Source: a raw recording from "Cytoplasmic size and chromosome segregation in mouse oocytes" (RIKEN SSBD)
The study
The authors make the cytoplasm of mouse oocytes smaller or larger, film these alongside controls, and ask whether cytoplasmic size affects the acentrosomal spindle and chromosome segregation in meiosis I.

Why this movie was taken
It is one of many recordings made to compare oocytes of different cytoplasmic sizes. Whether this oocyte was halved, doubled or a control was not recorded, nor was its stage at the first frame. It was not selected for its content and may be uneventful. Left panel: confocal fluorescence, a maximum projection of 11 planes 4 µm apart; green (EGFP) is probably spindle microtubules and magenta (mCherry) probably chromosomes, both inferred. Right panel: transmitted light, middle plane only. Each field is 53 µm wide; 199 frames about 5.02 min apart, 0 to 994.9 min. Whole-field jumps are probably the microscope re-centring on chromosomes, so it should be checked that the same cell stays in view. Sixteen frames are missing and black. Contrast is fixed per channel, images are smoothed (gamma 0.8), and bleaching is uncorrected. The projection removes depth.

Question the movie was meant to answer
How do the spindle and chromosomes behave over time in this oocyte, and is their behaviour related to cytoplasmic size?

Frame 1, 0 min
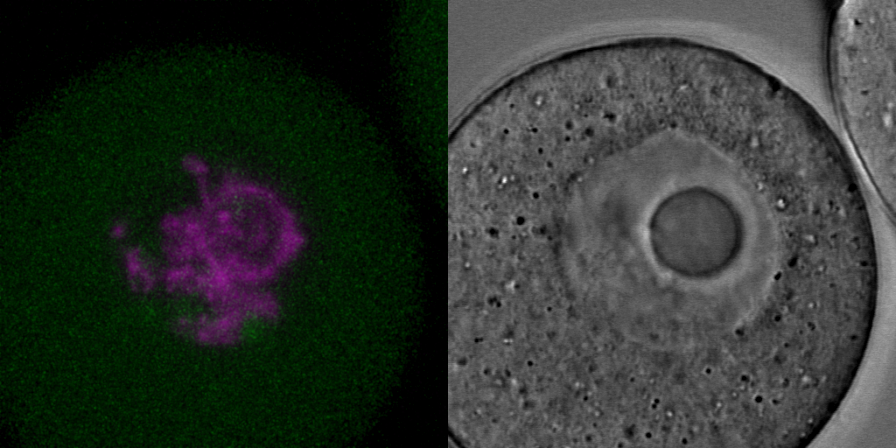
This is a mouse oocyte, a large cell that rests in prophase I with its chromosomes enclosed in a nucleus, the germinal vesicle. In other work, resumption of meiosis is driven by rising Cdk1 activity, which dismantles the nuclear envelope and condenses the chromosomes. Lacking centrioles, the oocyte builds its spindle from many microtubule-organizing centres around the chromosomes, sorts them into two poles, aligns the bivalents, moves the spindle to the cortex, and segregates homologues while extruding a small polar body. Changing cytoplasmic volume tests whether the amount of cytoplasm affects spindle assembly and how reliably anaphase waits for aligned chromosomes.

The oocyte is still at the germinal vesicle stage: a smooth nucleus about 25 µm wide excludes cytoplasmic granules and holds one round nucleolus. Chromatin, the probable mCherry signal, rings the nucleolus and spreads as strands through the nucleus, so individual bivalents have not yet formed compact bodies. The EGFP signal is mostly diffuse through the cytoplasm, with no spindle; a faint patch beside the chromatin may be an early microtubule-organizing centre. The envelope is angular and indistinct on one side, so breakdown may be near. The cell seems roughly 57 µm across, smaller than a typical full-grown oocyte, which would fit halving but does not prove it.

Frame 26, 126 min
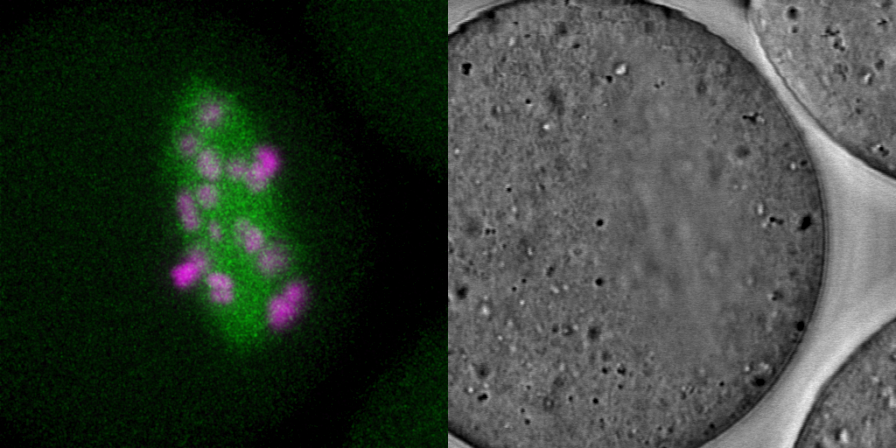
The oocyte has re-entered meiosis and built an elongated spindle, but its bivalents are not yet aligned. The nuclear envelope was still whole at 5 min; by 10 min it and the nucleolus were gone, and the chromatin then gathered into a dense mass until about 30 min. By 35 min microtubules, the probable EGFP signal, surrounded the chromosomes. By 45–55 min that array was lengthening and the mass had resolved into separate compact bodies.

Elongation was quick until about 80–85 min, then stalled near 31–33 µm. Bipolar sorting of microtubules by motors such as kinesin-5 probably drove it, as known in mouse oocytes. The ends are still broad, so the poles seem poorly focused.

Bivalents remain scattered along the spindle, many at its edges and some near its ends, suggesting prometaphase without stable biorientation. The spindle, seen as a granule-poor zone, lies off-centre and roughly parallel to the nearest cortex. Its centre stays about 22 µm from the nearest cell edge until 90 min, then drifts to about 18 µm by 126 min. That could be the start of migration, but in projection a small roll of the cell would look the same. Cell diameter is still about 57 µm.

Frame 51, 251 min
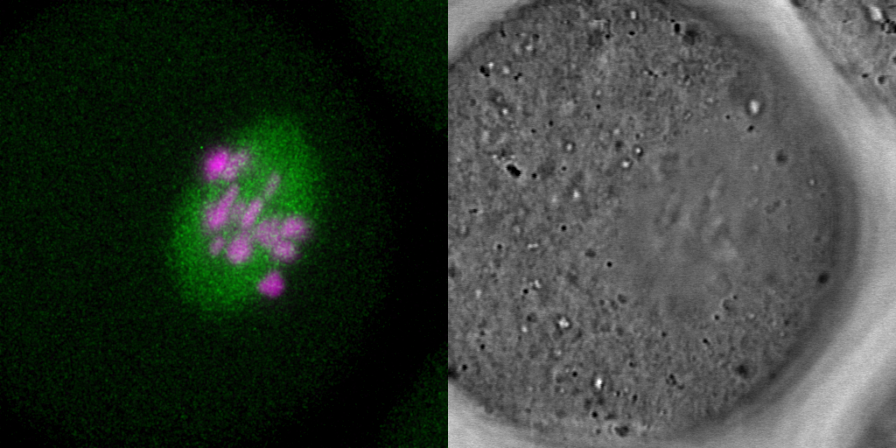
The oocyte gathers its bivalents at the spindle equator and is now in late prometaphase or an early, uneven metaphase. Between 126 and 166 min most bivalents converge on the middle, leaving one near a pole and another at the spindle's edge; by 191 min all lie in a central band. Kinetochore attachments and chromosome-arm motors probably drive this congression, as known from other oocytes. By 231–251 min several bivalents are drawn out along the spindle axis, suggesting opposing pull on homologues, though stable biorientation is not proven.

The spindle turns steadily, by about 140°, and its apparent length falls to about 25 µm as it widens. Some of this may be real compaction around the plate, but the bivalents' open, ring-like arrangement at 211 min suggests tilting out of plane, which would also spread the plate in projection.

The spindle's projected distance from the nearest cell edge first shrinks to about 16–17 µm by 141–171 min, then widens to about 22–23 µm by 221 min and is near 20 µm at 251 min. The cell outline loses focus over the same minutes, so the oocyte probably rolled and carried its off-centre spindle above or below the mid-plane. No net move to the cortex is evident. Homologues have not separated.

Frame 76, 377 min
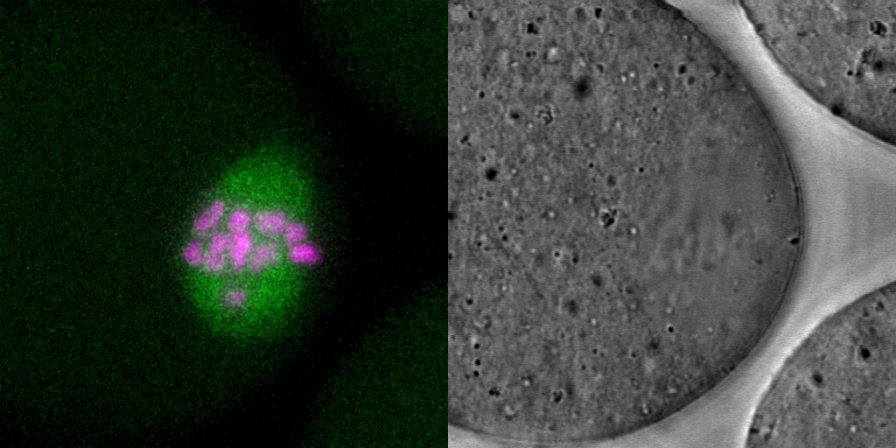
The oocyte now brings its spindle closer to the cortex while alignment remains incomplete. The gap from spindle centre to nearest cell edge falls from about 18 µm at 271–281 min to 16 µm by 322–342 min and about 12 µm by 377 min, so this is probably net migration, unlike the approach before 171 min, which reversed. In other mouse oocytes, actin assembled by formin-2 drives this move (PMC6959240); actin is not labelled here. The estimate is limited by projection and by the changing focus on the cell edge.

The spindle also swings by about 85° by 312–342 min, then returns by 367–377 min to lie roughly parallel to that cortex, so it is not yet held in a fixed orientation. Its apparent length drops from about 25 to 20–22 µm between 312 and 362 min while the plate spreads, which fits tilting out of plane better than true shortening. Most bivalents hold the equator, but one lies near a pole at 271 min and one lies toward a pole again at 367–377 min; they cannot be matched individually. Metaphase is therefore unstable, probably because some kinetochore attachments are still being corrected. No homologues separate, consistent with a checkpoint delay but also with normal timing, about six hours after envelope breakdown.

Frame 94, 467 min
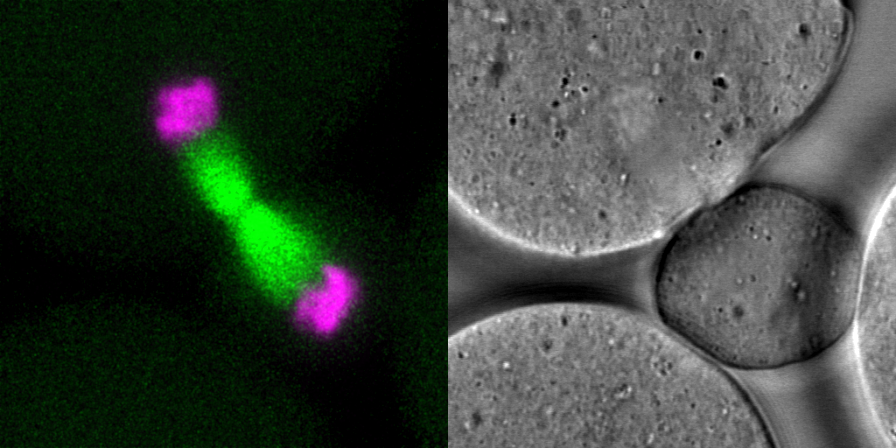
The oocyte completes homologue segregation and is dividing off its first polar body, about 7.5 h after envelope breakdown. Before that, the spindle tilted until it was seen nearly end-on at 407–422 min, then lay roughly parallel to the cortex again, still about 11 µm from it. By 437 min the bivalents formed a thick but continuous band, with none isolated near a pole, and they held it at 442 min.

Anaphase was then abrupt. At 447 min the band has broken into chromosomes spread along much of the spindle, the first sign of homologues parting, and by 452 min two sets are about 21 µm apart and the cortex beside the midzone has flattened inward. Probably APC/C activation freed separase to cleave arm cohesin. One chromosome body lay poleward of its set, but no chromosomes remained in the midzone; equal segregation cannot be counted.

By 462 min the furrow has already separated most of a polar body, and by 467 min the sets are compact and about 28 µm apart, one inside the oocyte and one in a polar body about 23 µm wide. The furrow pinches the midzone microtubules, probably bundling them. Such quick furrowing fits a midzone lying close beside the cortex: in other mouse oocytes, spindles not perpendicular to the cortex furrow about 10 min earlier than perpendicular ones (PMC6168559). The sideways spindle may have contributed to this rather large polar body.

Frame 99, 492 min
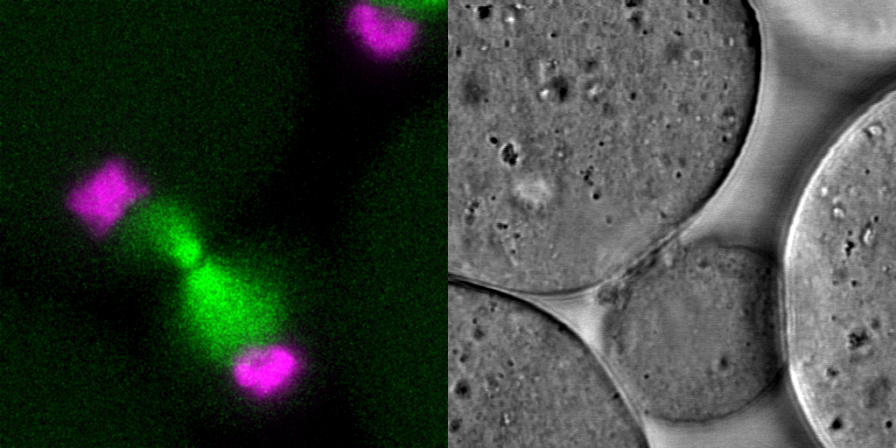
The oocyte moves from furrowing into late cytokinesis, narrowing its bridge to the polar body and forming a midbody. A thin gap in the probable microtubule signal crosses the neck, clear by 472 min, and the neck then narrows to about 2 µm. In other dividing cells such a gap marks tightly overlapped microtubules packed with proteins that block label access; severing is not shown, as the two halves still meet there.

The chromosome sets go on separating, from about 28 µm at 467 min to a maximum near 31 µm at 477 min, so anaphase elongation continued briefly after the furrow had formed. They then draw in to about 28 µm by 492 min, through a shortening midzone or tilt. Microtubules dim and thin on the oocyte side, while those in the polar body splay into a broader, fading fan. Bleaching would not explain this asymmetry, so spindle disassembly is probably under way, perhaps faster in the oocyte. Both sets stay compact, with no visible nucleus reforming, as expected when meiosis II follows directly; no second spindle has appeared. The extra chromosome mass outside this oocyte probably belongs to a neighbour.

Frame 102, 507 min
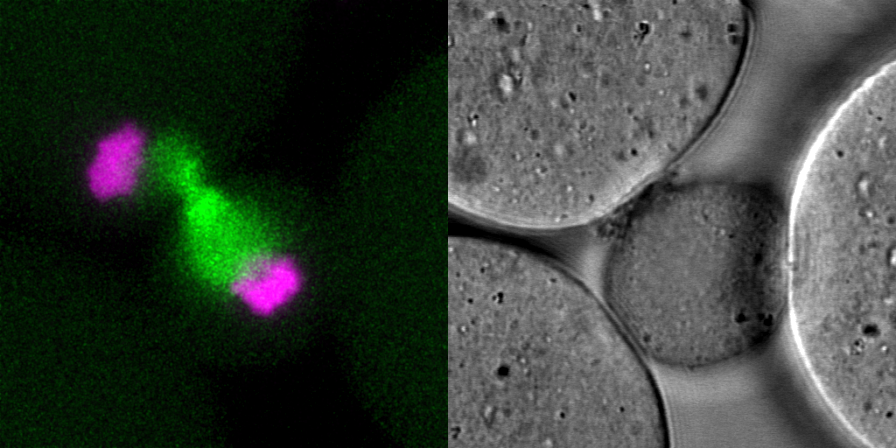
The oocyte stays in late cytokinesis, with its chromosome sets no longer held as far apart. Their projected separation falls from about 28 to 23 µm by 502 min, then holds. Relaxation of the weakening midzone could allow this, but the polar body drifts in and out of focus at the same time, so tilting toward the viewing axis may explain much of it.

The midbody is changing too. The dense microtubule knob on the oocyte side of the neck persists to 502 min, then dims and frays by 507 min, and the thin gap becomes hard to resolve. The polar-body half stays brighter, supporting earlier loss of microtubules on the oocyte side. The halves still meet, so abscission is not shown.

The oocyte's chromosomes shift from a blocky mass to a narrower plate, probably through rotation. Both sets remain compact with no nucleus reforming, consistent with Cdk1 activity returning for meiosis II, though no new spindle is visible.

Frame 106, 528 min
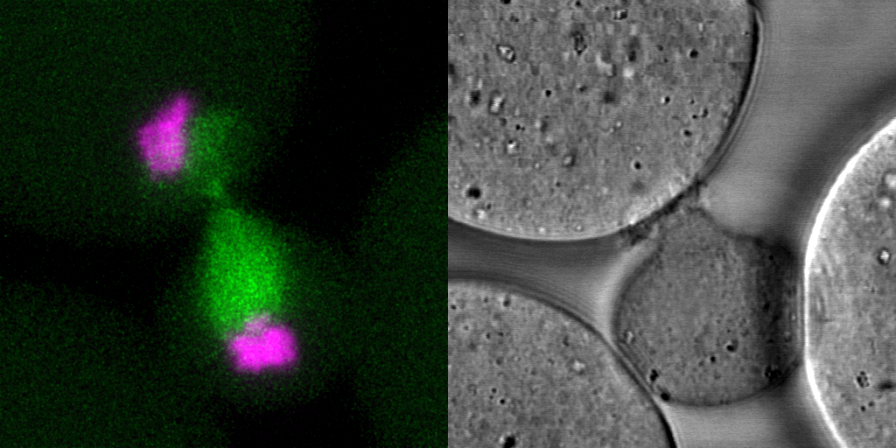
The oocyte is dismantling its midzone from the neck outward, while a thin link to the polar body persists. The dense microtubules beside the neck on the polar-body side lose their edge by 518 min, leaving an even, dimmer fan up to that chromosome set. The neck strand thins to a faint point by 528 min, and the oocyte side is reduced to a hazy patch beside its chromosomes. Loss of bundling proteins as the midbody matures could explain this, with bleaching adding to the dimming. Abscission is still not shown.

The polar body swings relative to the oocyte: the line joining the chromosome sets turns by about 25°, and their separation recovers from 23 to 27 µm. This favours tilting over midzone relaxation as the cause of the earlier shortening. The polar body also appears drawn to a cone at the neck, suggesting it remains tethered there, though focus varies.

Both chromosome sets stay compact. While the midzone fades, the probable microtubule signal on the oocyte's own chromosomes rises by nearly half between 507 and 528 min, which bleaching cannot produce. The hazy patch is therefore probably partly new microtubules gathering on the chromosomes for meiosis II, mixed with midzone remnant.

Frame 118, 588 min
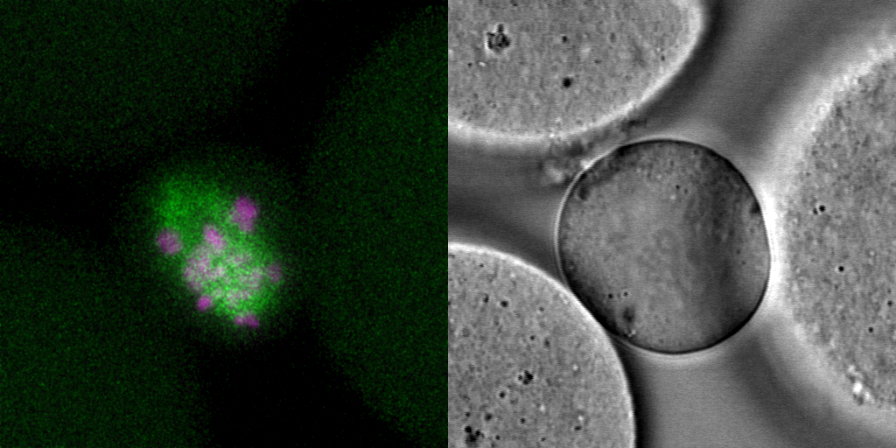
The oocyte and its polar body both pass directly into meiosis II, each building a spindle without re-forming a nucleus. By 538 min the microtubule link is gone, and by 548 min the polar body's cone has flattened, so its tether has probably been released, though membrane abscission is not resolved. Over the same minutes the compact chromosome sets break up into separate bodies, probably sister-chromatid pairs, inside new microtubule arrays. The oocyte starts first: its chromosomes loosen by 533 min, those of the polar body about 10 min later. The polar body's chromosomes also move from its far side toward the cell centre.

The oocyte's spindle reaches about 20 µm by 558 min and at least 22 µm by 578 min. The polar body's stays shorter and rounder, about 14–16 µm, until 578 min, then lengthens to about 18 µm at 583 min and 20 µm at 588 min. This could be bipolar elongation, or tilt into view. Rising Cdk1 activity in each cell, started while they shared cytoplasm, probably drives both.

By 588 min the view has re-centred on the polar body, leaving the oocyte's spindle out of view. The round, roughly 25 µm polar body holds an elongated spindle with scattered, unaligned chromosomes, so later frames may not report on the oocyte.

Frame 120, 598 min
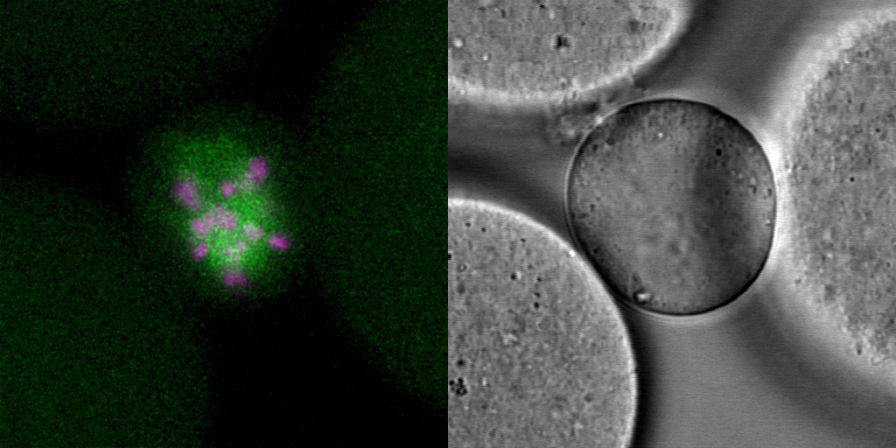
The polar body stays in a prometaphase-like state of meiosis II: its chromosomes are still unaligned and its spindle is probably beginning to tilt. Chromosomes remain separate bodies crowded toward one half of the spindle, with several along its edges and one at the end, and no equatorial band forms. Some bodies look more distinct, but this may be rotation or lower microtubule signal around them.

Microtubules, the probable EGFP signal, become dimmer and more diffuse at the chromosome-poor end, while those among the chromosomes keep their brightness. Chromatin-driven nucleation, known in oocytes, could favour survival there. Tilt or defocus of that end is at least as likely, since the array's projected length also slips slightly, to about 17–19 µm, so disassembly is not established.

The array still spans most of this approximately 25 µm cell, which keeps its size, and the oocyte's spindle remains out of view.

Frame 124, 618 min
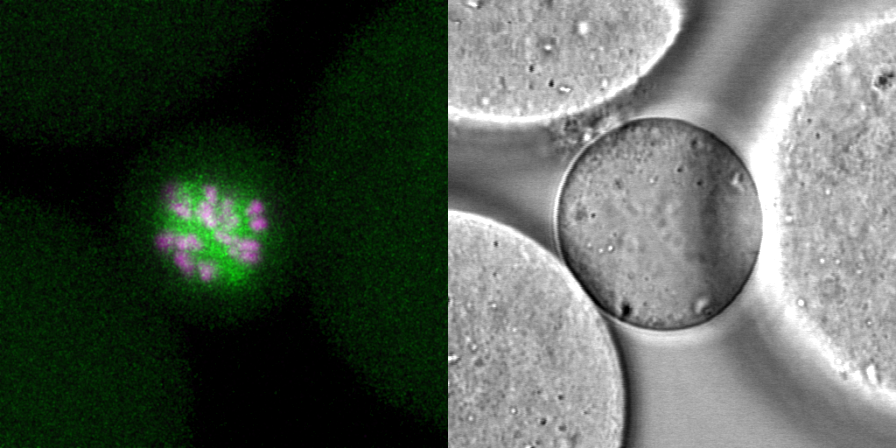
The polar body gathers its chromosomes into a more compact ring-like arrangement around a shorter-looking microtubule array, still without separating sisters. The chromosomes, crowded toward one end at 598 min, spread more evenly by 608 min. At 613 min they form a rosette, most of them at the rim with microtubules between them. By 618 min the projected array spans about 15 µm rather than 17–19 µm, and its dim, chromosome-poor end is no longer distinct.

The simplest reading is that the spindle has tilted toward the viewing axis, showing a chromosome belt nearly end-on; in mouse oocytes, such belts form around the spindle during prometaphase. Real shortening, or collapse into a rounded array with poorly separated poles, could look the same, so congression is not proven. Microtubules remain dense among the chromosomes, and their peak signal rises as the array rounds up, which argues against disassembly. The polar body stays round and about 25 µm wide, with no furrow.

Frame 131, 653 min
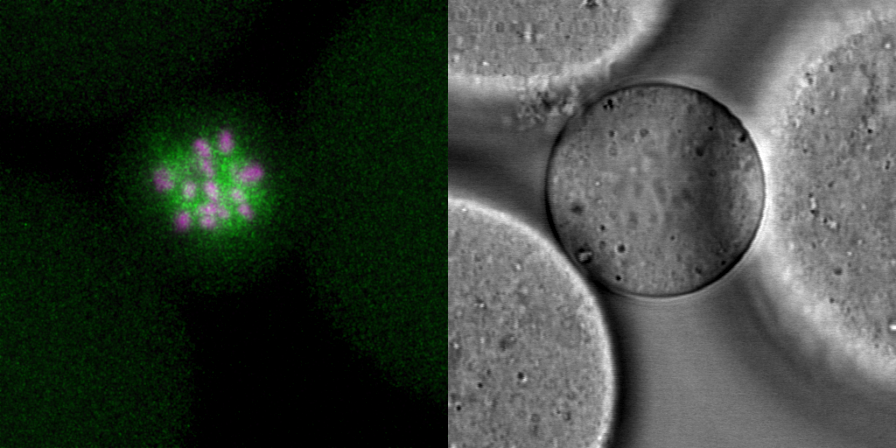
The polar body keeps its meiosis II spindle at full length but still cannot align its chromosomes, and the spindle does not hold a fixed orientation. Microtubules lengthen in projection from about 15 to 18 µm by 628 min and 20 µm at 643 min, swing to a different axis, then look compact again by 653 min. This reversal favours tilting over the collapse considered earlier. The spindle may turn inside the cell, perhaps for lack of firm cortical anchoring, or the whole polar body may roll; shifting granules do not distinguish these.

The side views show blunt, poorly focused ends and chromosomes spread along the spindle, several near one end at 643 min. The 618 min rosette was therefore probably scattered chromosomes seen end-on, not a true equatorial belt, and the similar one at 653 min is no proof of congression. Stable biorientation is probably still lacking. No sister separation or furrow appears, and this reports on the polar body, not the oocyte.

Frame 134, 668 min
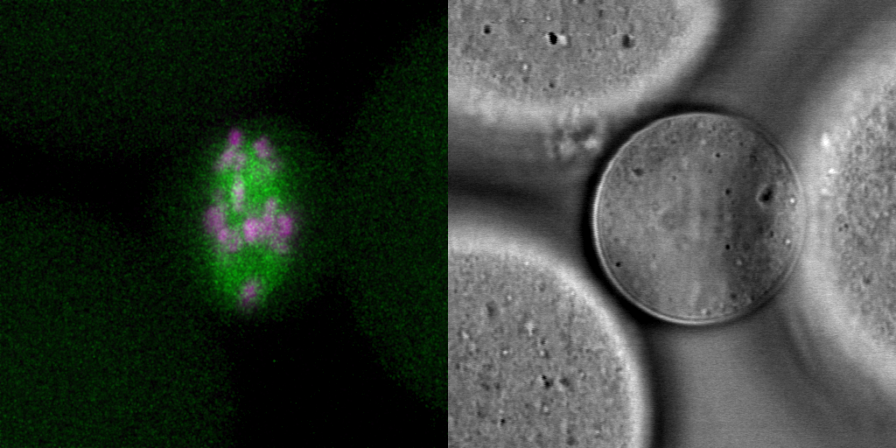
The polar body has now gathered part of its chromosome set near the middle of its meiosis II spindle, but metaphase is still incomplete. Seen end-on through 663 min, the chromosomes formed a compact rosette. By 668 min the spindle lies side-on, about 21 µm long, with roughly half the chromosomes in a loose band near its equator, a smaller cluster toward one end and one body at the other. This looks more ordered than the scatter at 643 min and is probably partial congression; the chromosomes left near both ends probably still lack stable biorientation. They do not form two matching sets, so this is not anaphase.

The change within five minutes again fits fast reorientation better than true doubling in length. One large granule keeps roughly its place, but it lies near the likely turning axis, so spindle rotation and whole-cell rolling remain indistinguishable. The spindle nearly spans this 25 µm cell, yet cortical contact evidently does not hold it in place.

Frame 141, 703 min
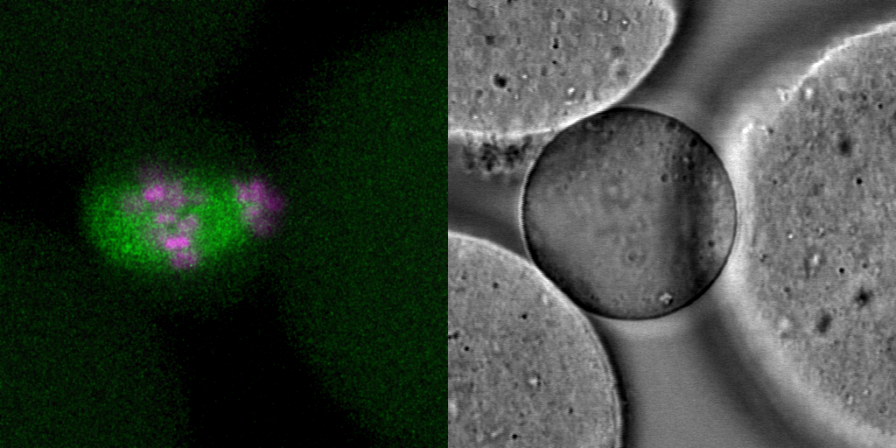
The polar body keeps its meiosis II spindle bipolar but fails to complete alignment, and the whole array turns almost continuously. If the end with the chromosome cluster is the same one throughout, it sweeps through about three-quarters of a turn in one direction in 35 min. The spindle spans about 19–21 µm, except for a foreshortened 16 µm at 688 min, so some tilting accompanies the in-plane turn. Granules are rearranged between frames and the large one at 668 min is lost, so its apparent stability was weak evidence; rolling of the whole cell is plausible, though focus changes keep spindle rotation possible.

Most chromosomes hold a ragged mid-spindle band, so congression is partly maintained. The cluster moves modestly outward, and by 698–703 min it sits beyond the dense microtubules against the cortex, probably mono-oriented or poorly attached. The single body at the other end does the opposite: it lies about 8 µm from the spindle centre until 683 min, about 7 µm at 693 min and 6 µm at 698 min, and is no longer distinct at 703 min, so it is probably congressing, though the band could be hiding it. The unequal groups and the absence of a furrow argue against anaphase.

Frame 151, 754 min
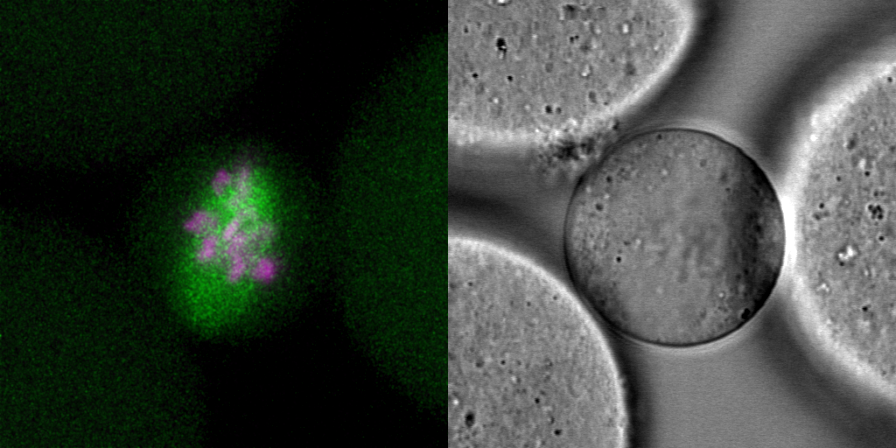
The polar body remains in prometaphase-like meiosis II, but its outlying chromosomes are now returning toward the rest. Until 734 min the cluster stays at the spindle tip, about 10–11 µm from the ragged mid-spindle band. At 744–749 min some bodies are still at the tip while others trail inward along the microtubules, and by 754 min the outermost lies about 7 µm out, while the microtubules still span about 20 µm. Foreshortening cannot explain a return that proceeds over several frames at constant spindle length, so renewed congression is likely. Most chromosomes now occupy one half of the spindle, so this is not a metaphase plate.

On the other side of the band a body reappears about 5–6 µm from the spindle centre at 718–728 min, then nears the band again by 744 min. If it is the one lost at 703 min, it had been hidden or had slipped out, and was not stably aligned.

The spindle barely turns until 719 min, then swings about 80° by 749 min and settles back about 20°, so it is still not firmly anchored. No sister separation or furrow appears, consistent with unresolved attachments or the cytostatic arrest known in meiosis II oocytes.

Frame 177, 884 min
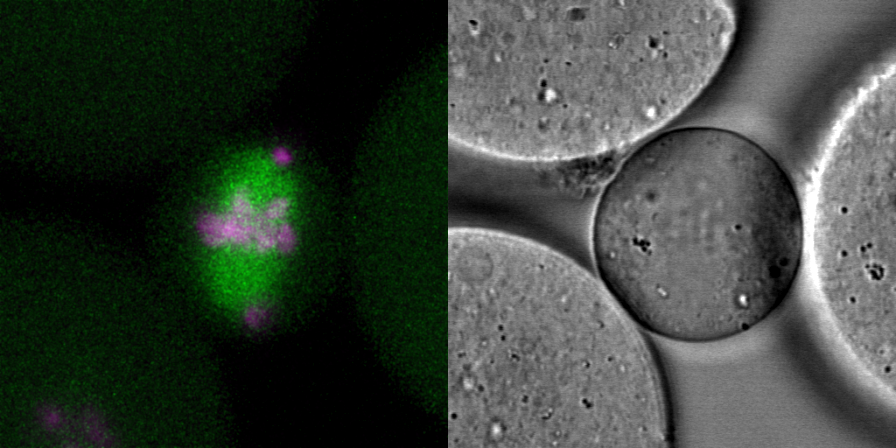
The polar body finally reaches a near-metaphase state in meiosis II, but does not keep all its chromosomes aligned and does not separate sisters. By 774 min most chromosomes have gathered into a distinct band across the spindle's middle, with one body left at a spindle tip, about 10 µm away.

A second chromosome then leaves the band for the opposite pole. Until 794 min that half of the spindle is empty; a body stands about 6 µm from the band at 804–809 min and reaches the tip, over 9 µm away, by 819 min. The first outlier keeps its distance meanwhile, so tilt does not explain the move. This chromosome probably lost its attachment to one pole and was drawn to the other. Both tips still carry one body at 884 min, about 19 µm apart, probably mono-oriented or poorly attached. With most chromosomes still in the middle, this is not anaphase.

The spindle stays about 18–20 µm long and still reorients, swinging about 80° between 829 and 844 min, so it is not firmly anchored. A checkpoint signal from the polar outliers or cytostatic arrest could explain the delay.

The chromosomes that appear in an adjacent cell lie in a neighbour, not in the original oocyte, which is the cell touching the debris at the former neck.

